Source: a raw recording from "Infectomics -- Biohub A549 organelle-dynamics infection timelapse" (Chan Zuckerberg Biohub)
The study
The archive films live A549 human lung adenocarcinoma cells carrying fluorescent organelle reporters, uninfected or infected with Zika or Dengue virus, on Mantis, a label-free and light-sheet fluorescence microscope.

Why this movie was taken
It is one field of a collection made to follow organelles during infection, not chosen for any event. These cells (well C2) received Zika virus at MOI 5; the experiment has 8 infected fields and 8 uninfected ones. Fields of one well may overlap. Top panel: fluorescence, green = G3BP1, a cytosolic protein that gathers in stress granules; magenta = mCherry viral infection sensor. From general knowledge, not the record, such sensors are anchored in the endoplasmic reticulum and move to the nucleus when cut by the viral protease. Bottom panel: label-free phase of the same field, one plane. 100 frames, 10 min apart, 15 to 31.5 h after infection (taking the archive's time as the first frame); 0.189 µm per pixel. Fluorescence is a projection that may miss part of the cells' depth, shown at gamma 0.7 with fixed contrast; bright parts can saturate. Bleaching, drift and focus are uncorrected.

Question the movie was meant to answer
Do G3BP1 distribution, sensor location and cell shape change during this period of infection, and if so when and in which cells?

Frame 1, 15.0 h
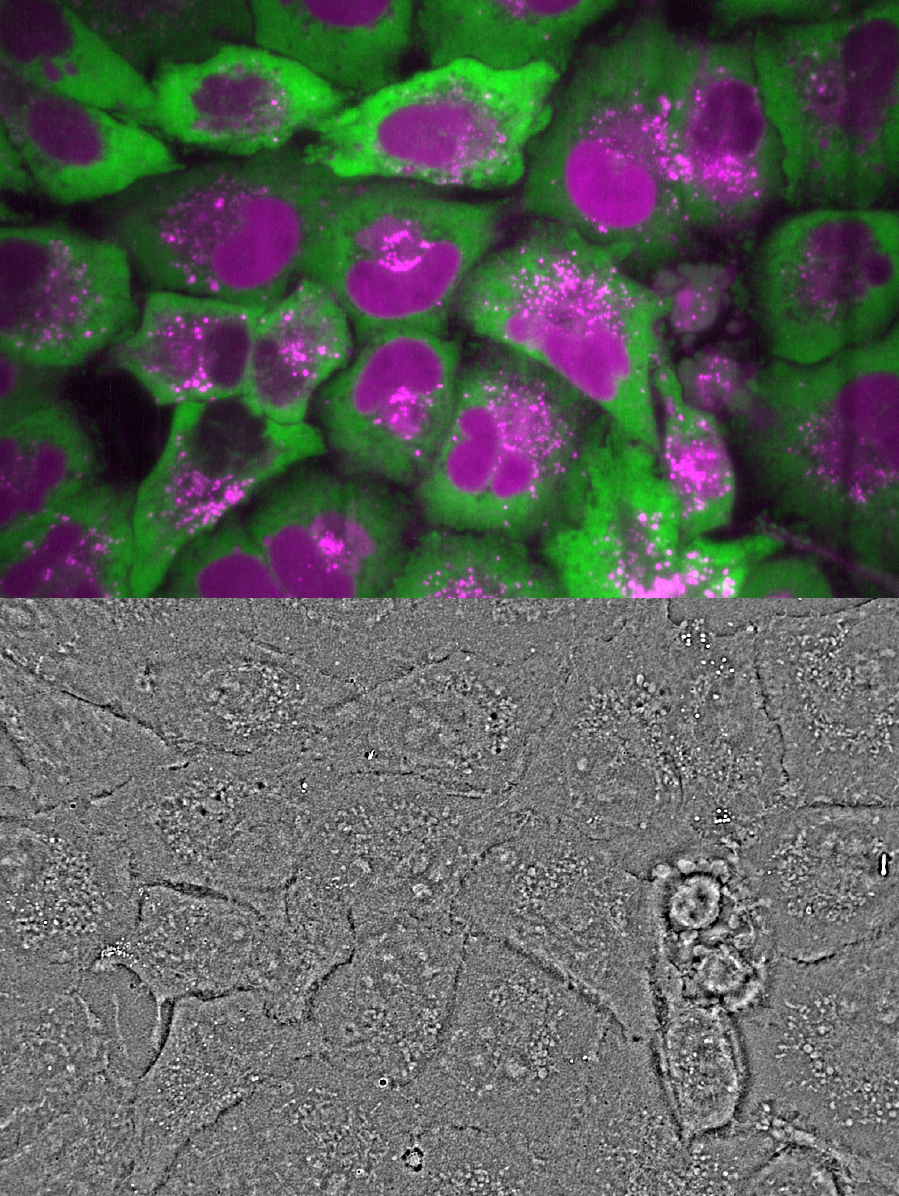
These A549 lung epithelial cells form a nearly confluent sheet 15 h after receiving Zika virus, whose RNA is translated and copied on remodelled endoplasmic reticulum. The viral protease cuts the polyprotein at those membranes. If the sensor works as such reporters usually do, the same protease frees its mCherry to enter the nucleus. G3BP1 normally stays dispersed in the cytosol and condenses with stalled mRNA into stress granules when translation initiation is blocked. The movie asks whether infection triggers that condensation, or cell collapse, and in which cells.

Infection already looks advanced but uneven. Many nuclei are filled with mCherry, suggesting protease activity. Others still look dark or dim, including the elongated cell at lower left, the adjacent pair above it, a large cell at upper right and cells at both edges, so those may be uninfected or at an earlier stage. Several nuclei are kidney-shaped or lobed around a juxtanuclear cluster of mCherry puncta. A replication compartment could indent them, but uninfected sensor cells of this experiment show the same lobed nuclei and perinuclear puncta, so neither marks infection by itself. G3BP1 is diffuse and excluded from nuclei, with no clear stress granules; its differing brightness probably reflects expression level and cell thickness. Most cells remain flat and spread. Two touching, rounded and blebbed bodies with little G3BP1 could be sister cells at the end of mitosis or dying cells; one frame cannot tell.

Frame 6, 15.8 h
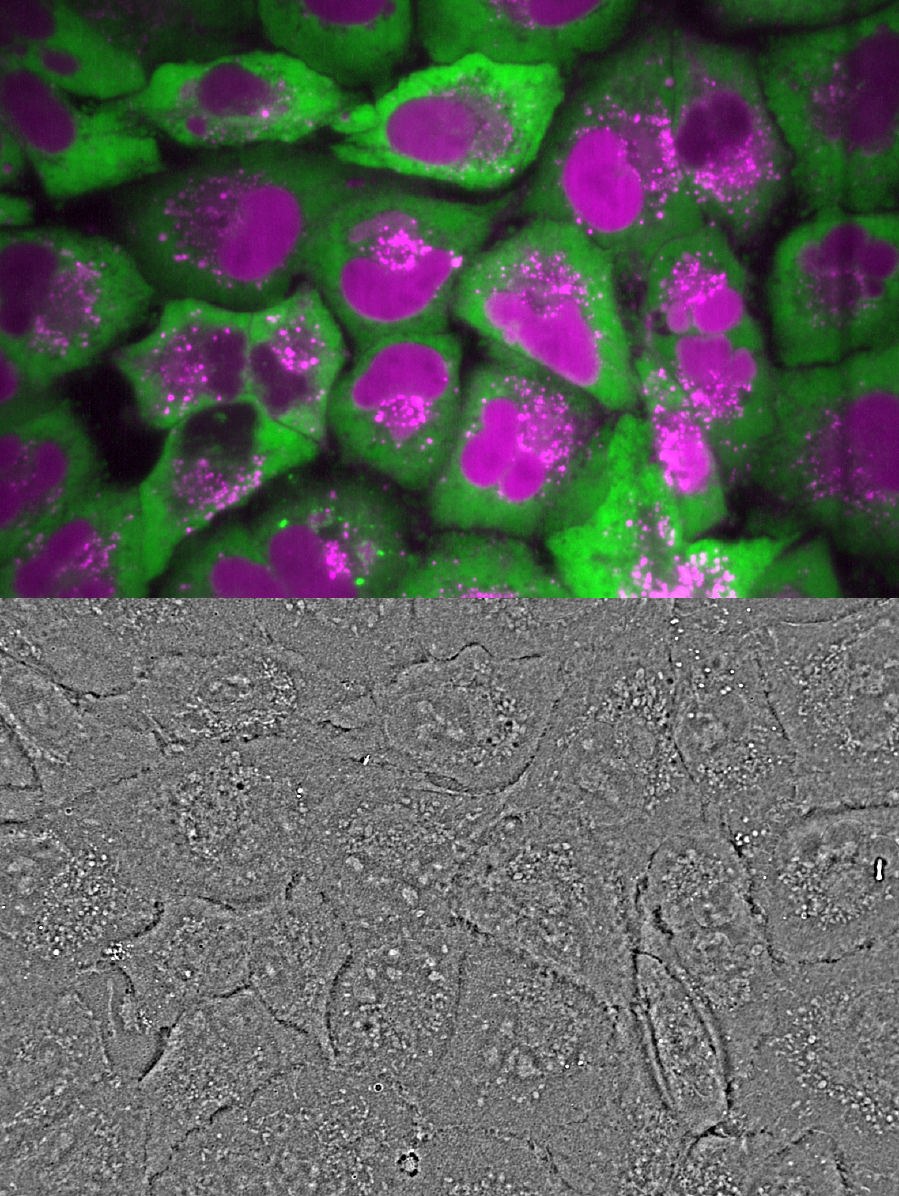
Two sister cells are finishing division: the rounded, blebbed bodies seen at 15 h flatten against each other within 50 minutes, lose their surface blebs and gain thickness of G3BP1-filled cytosol. Such blebbing is common as cortical tension shifts at mitotic exit. Their mCherry, dim and diffuse at 15 h, concentrates into compact masses by 15.3 h and fills two lobed nuclei by 15.8 h, as expected when nuclear envelopes reseal and import resumes. If the sensor reports cleavage, the mother was probably infected yet still able to divide.

In a sensor-positive cell at the bottom edge, G3BP1 condenses into small bright foci by 15.3 h, and fewer remain by 15.8 h. These are probably stress granules, formed when translation initiation stalls, then dissolving or fusing. PKR sensing viral RNA is a plausible trigger, since Zika induces PKR-dependent eIF2α phosphorylation in A549 cells after 12 h of infection (PMC10653888), though nothing here reports it. Its sensor-positive neighbours keep G3BP1 diffuse, so protease activity alone does not predict granules.

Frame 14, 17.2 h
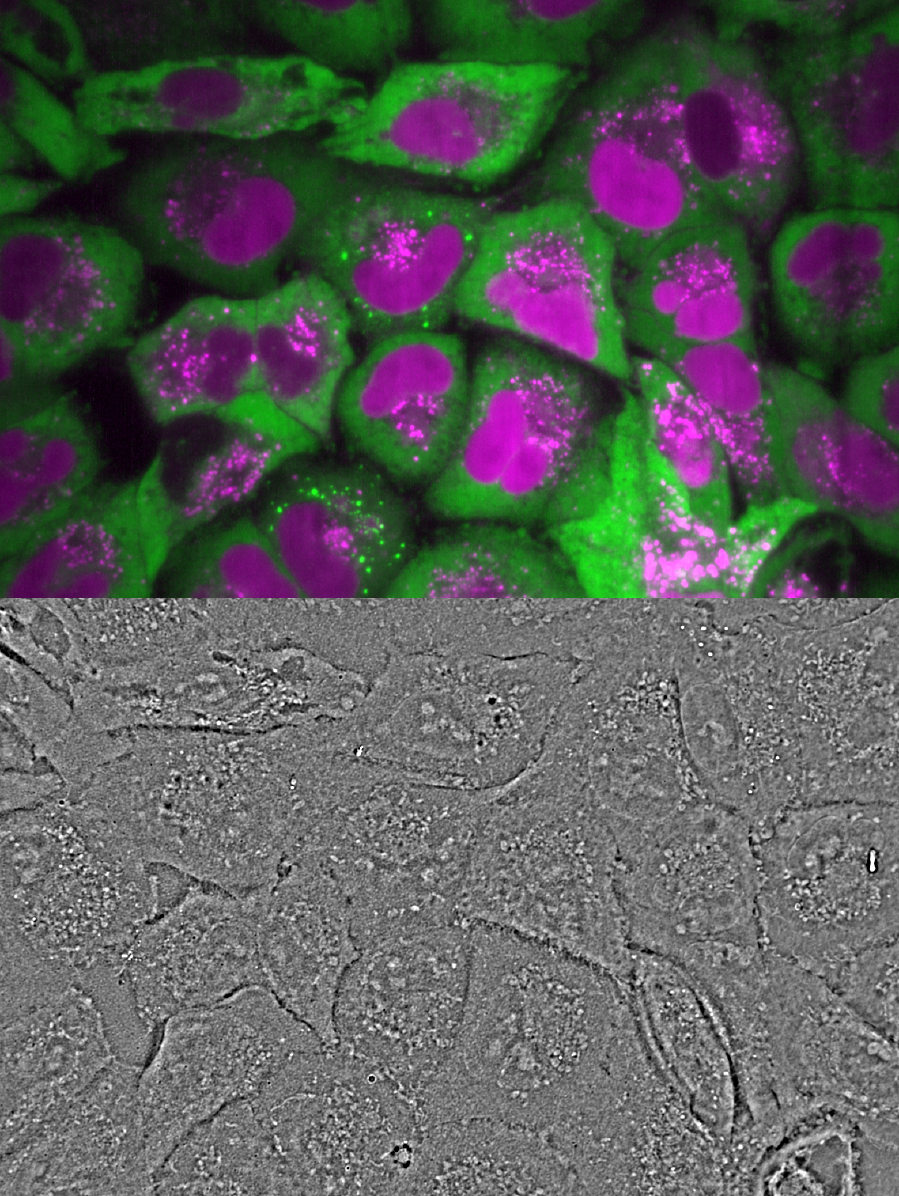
Stress granules now come and go within one cell and appear in another. In the bottom-edge cell, G3BP1 foci keep thinning out until about 16.8 h, then a fresh burst scatters through the cytosol by 17.2 h, so granules dissolve and reassemble within two hours. A second sensor-positive cell, left of centre, builds its own foci from about 16.2 to 16.3 h, while its crescent-shaped nucleus curves around clustered mCherry puncta. Both cells stay spread. Most sensor-positive neighbours, including brighter ones, keep G3BP1 diffuse. Translation probably stalls when a cell's own RNA sensing outruns the suppression of granules reported for Zika (PMC5225315, PMC6613768).

At the right edge, a sensor-positive cell loses its nuclear boundary at 16.2 h and rounds up by 16.3 h, with its mCherry spread through the cell. By 17.0 h a spread cell with a refilled nucleus lies there. This is probably another division, with nuclear envelope breakdown and resealing, though the edge hides much of it.

G3BP1-free, vacuole-like spaces also begin to open, in a cell at the lower-right corner from about 16.5 h and at the margin of the elongated upper-left cell by 17.2 h. They could be swollen compartments or places where thin cytosol retracts.

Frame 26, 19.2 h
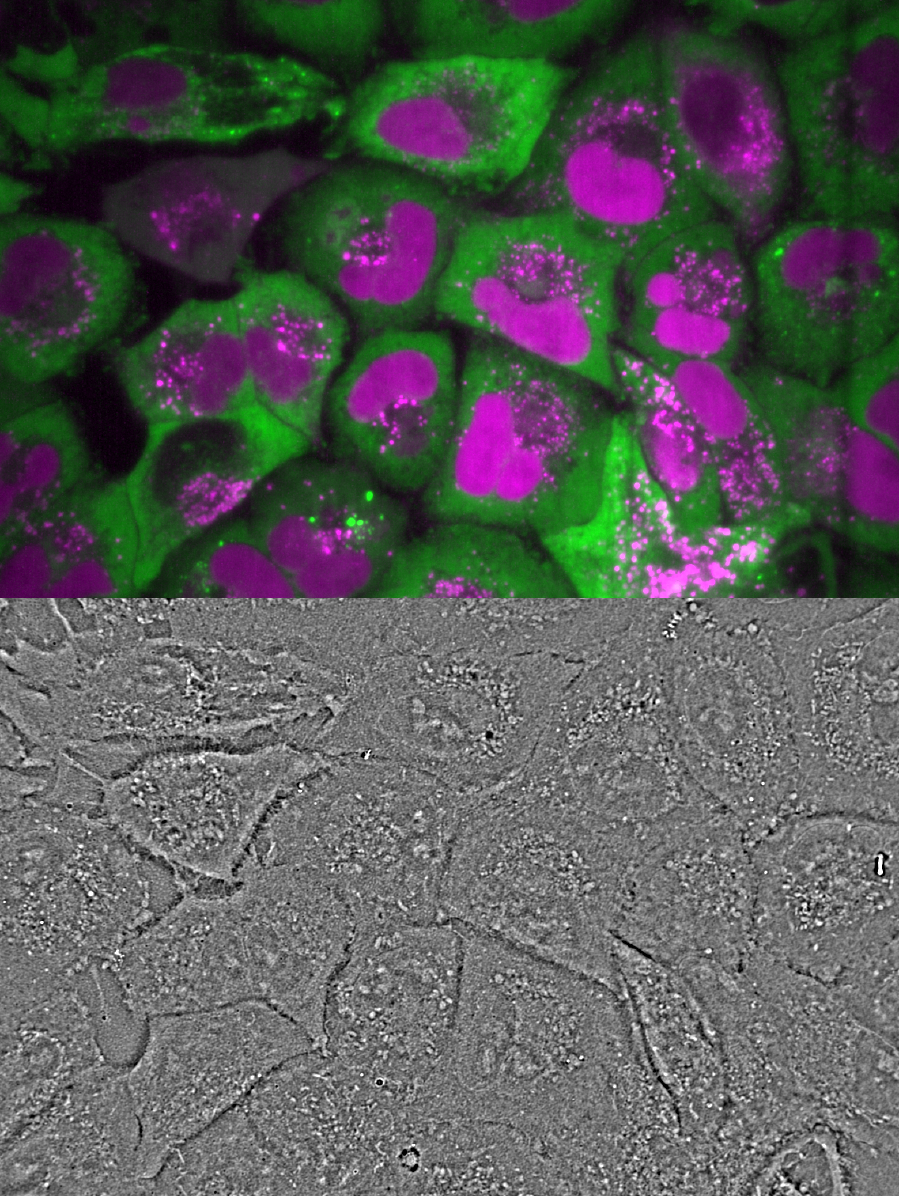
The elongated upper-left cell swells with G3BP1-free spaces and then assembles stress granules. The spaces enlarge from 17.5 h until thin rims and strands of G3BP1 border them at 18.5 to 18.8 h; by 19.2 h they have shrunk and many bright foci line the remaining cytosol. The order suggests a shared stress, perhaps a change in cell volume, but does not show that one causes the other.

Stress granules also prove reversible. The cell left of centre loses its foci by about 18.5 h and returns to diffuse G3BP1, consistent with restarting translation. The bottom-edge cell keeps fewer, larger foci, probably through fusion plus dissolution. A sensor-positive cell at the right edge assembles foci from about 18.0 h without obvious swelling.

The sensor begins to report in cells that looked negative. Nuclear mCherry rises gradually in the pair left of centre while both cells stay spread, suggesting protease accumulating without mitosis. In the sensor-positive cell below the elongated one, by contrast, mCherry leaves the nucleus abruptly at 19.0 h, and by 19.2 h the cell contracts with a sharp outline while G3BP1 looks fainter. Loss of the nuclear barrier through mitotic entry fits best, although early death could look similar so far.

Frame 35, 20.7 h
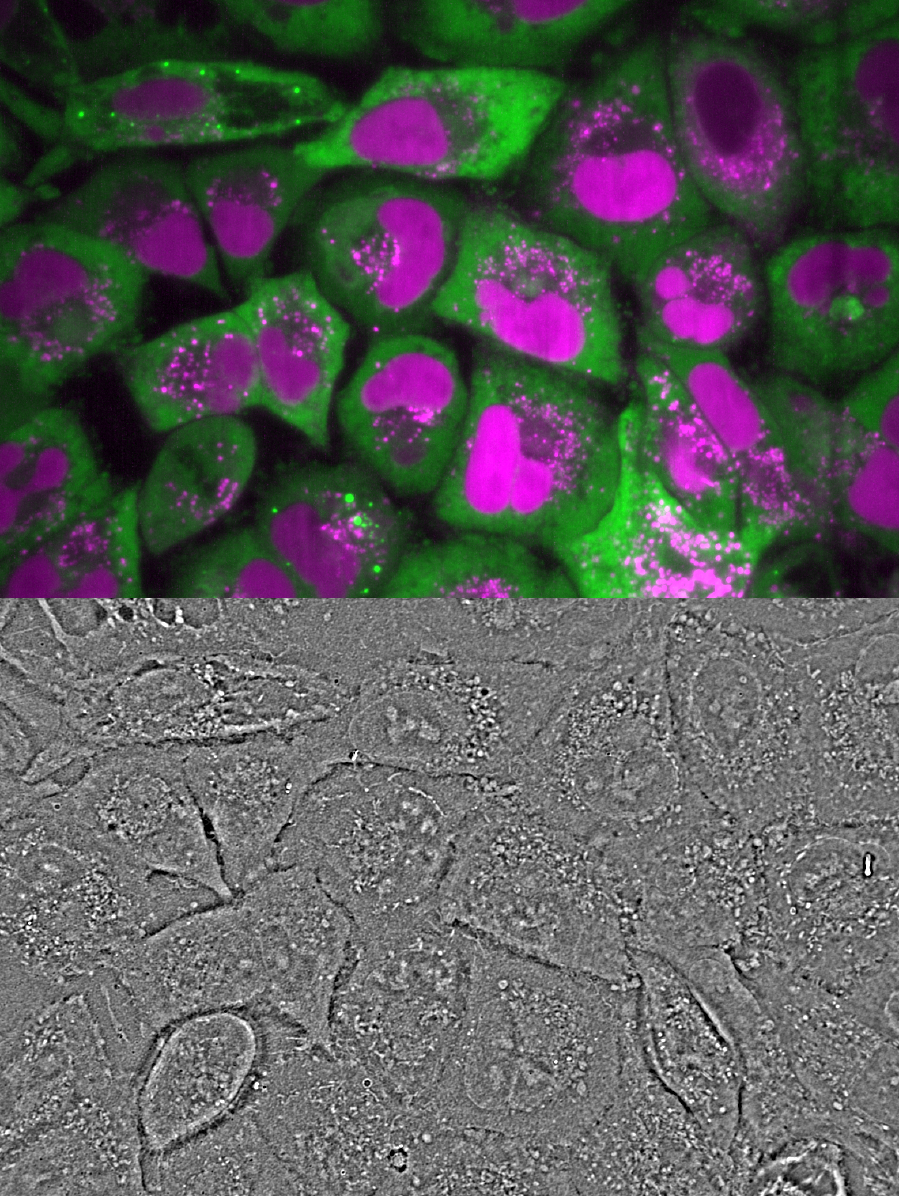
The upper-left sensor-positive cell divides: it rounds by 19.5 to 19.7 h, cleaves amid surface blebs at 19.8 h, and by 20.7 h both flattening daughters have mCherry-filled nuclei and cytosolic G3BP1. Nuclear envelope breakdown released the sensor's mCherry, and the reassembled nuclei imported it again. G3BP1 looks faint while the cell is round, probably because it mixes into the nuclear volume and the cell rises beyond the imaged depth. A sensor-positive cell can therefore still divide.

The adjacent pair left of centre, dark or dim in the nucleus at 15 h, now holds clearly mCherry-filled nuclei without having divided, so protease activity probably appeared in them during filming. The lower-left cell with the mCherry-dark nucleus instead retracts and rounds between 20.3 and 20.7 h, and G3BP1 fills the space its nucleus had excluded, as expected once the envelope opens at mitosis.

Stress granules stay cell-specific. The elongated upper-left cell carries discrete round foci, the bottom-edge cell keeps a few large ones, and the right-edge cell has nearly lost its small foci, leaving one G3BP1 patch in its nuclear notch. Granules are thus coarsening in some cells and dissolving in others, probably as each cell's translational block varies.

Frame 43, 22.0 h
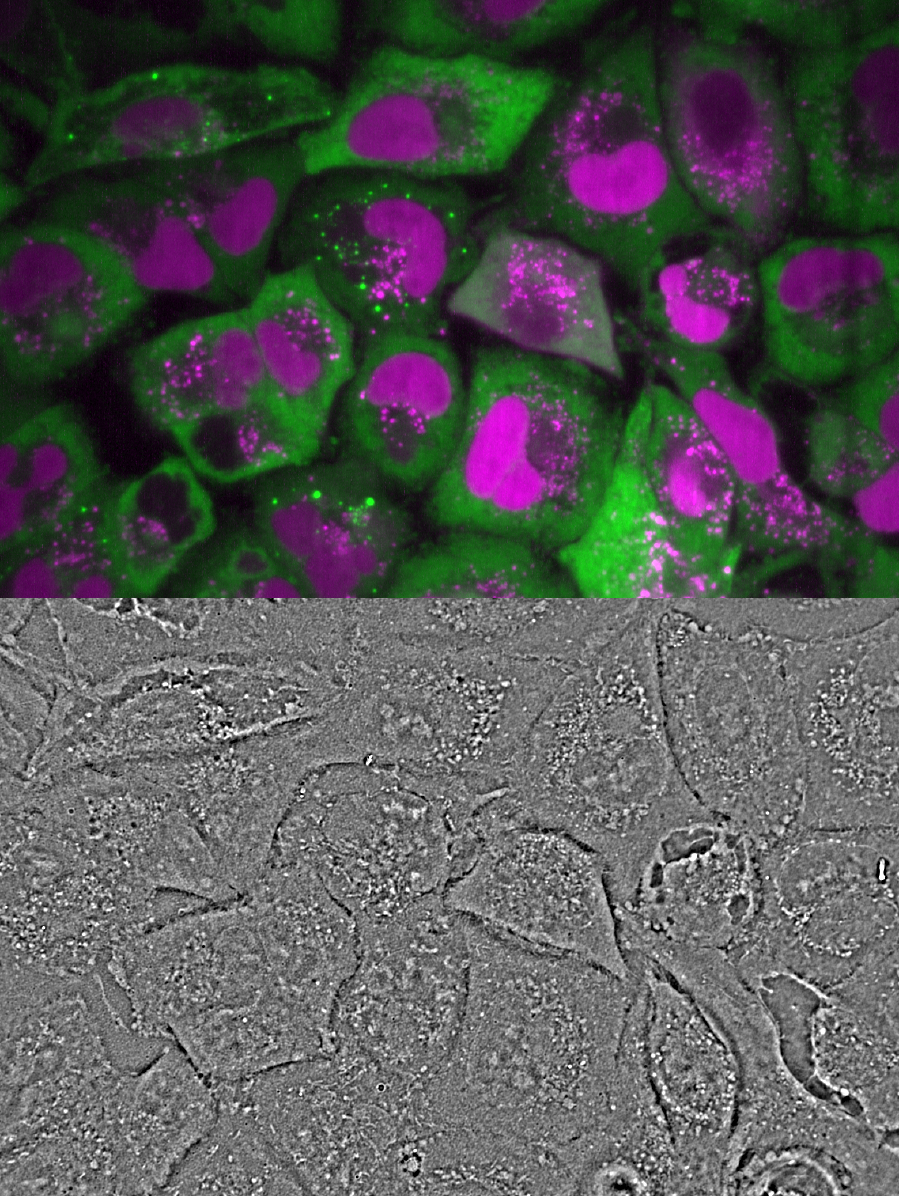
Stress granules can return after dissolving, here just after a brief swelling. The cell left of centre, probably the one that cleared its foci by 18.5 h, has diffuse G3BP1 at 20.8 h, opens G3BP1-free spaces around its margin by 21.0 h, and at 21.2 h, as these begin to close, scatters dozens of small foci; fewer, larger ones remain by 22.0 h. Granules can cycle in hepatitis C-infected cells through PKR and GADD34, and similar feedback may act here, but a volume change or edge retraction could also be the trigger.

The lower-left cell did divide, by 21.0 h. Both daughters rebuild nuclei that exclude mCherry, so division alone does not load nuclei with sensor; these cells probably have little protease activity.

Between 21.8 and 22.0 h, the central sensor-bright cell contracts to an angular shape and its nuclear mCherry mixes with cytosolic G3BP1. The nuclear barrier has failed, through either mitotic entry or death. Its small round neighbour to the right develops peripheral spaces lacking G3BP1 from 21.8 h, and a gap widens beside a cell at the right edge from 21.5 h. Zika induces ER-derived vacuoles in other cells (PMC6971992), although retraction could contribute.

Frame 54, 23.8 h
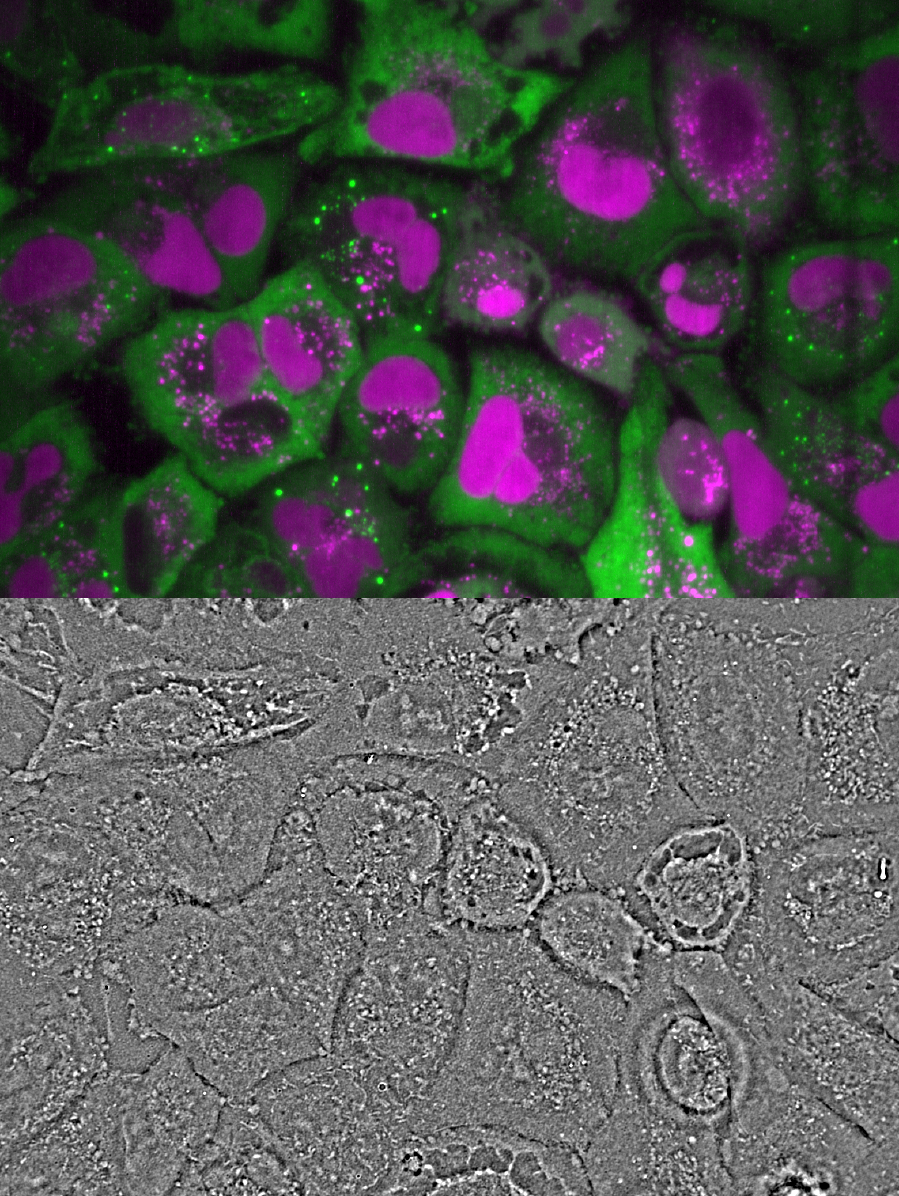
The central cell was entering mitosis, which settles the choice left open at 22.0 h: it rounds by 22.5 h and has cleaved by 23.0 h, and its daughters respread. Sensor mCherry returns to their nuclei unequally, filling one by 23.8 h while the other stays dimmer, probably reflecting different rates of nuclear reassembly and import. A sensor-positive cell at the top edge also rounds at 23.2 h, probably to divide. The lower-right sensor-positive cell loses its nuclear boundary by 23.3 h and rounds, probably beginning its own division, although early death would look similar so far.

Swelling is again followed by granules. The right-edge cell with the lobed nucleus opens G3BP1-free spaces from 22.3 h and closes them at 23.3 h, just as many small G3BP1 foci appear. Its lower neighbour does the same, its gap closing at 22.7 h as foci scatter. The bright top-centre cell and a broad bottom-edge cell gain similar spaces, while the small round cell keeps its own. These could be swollen ER or large endocytic vacuoles, or fluid pockets left where cell edges retract; the quick recovery argues against irreversible paraptosis-like collapse. The foci suggest a translational block that may share a cause with the swelling, but timing alone cannot prove it.

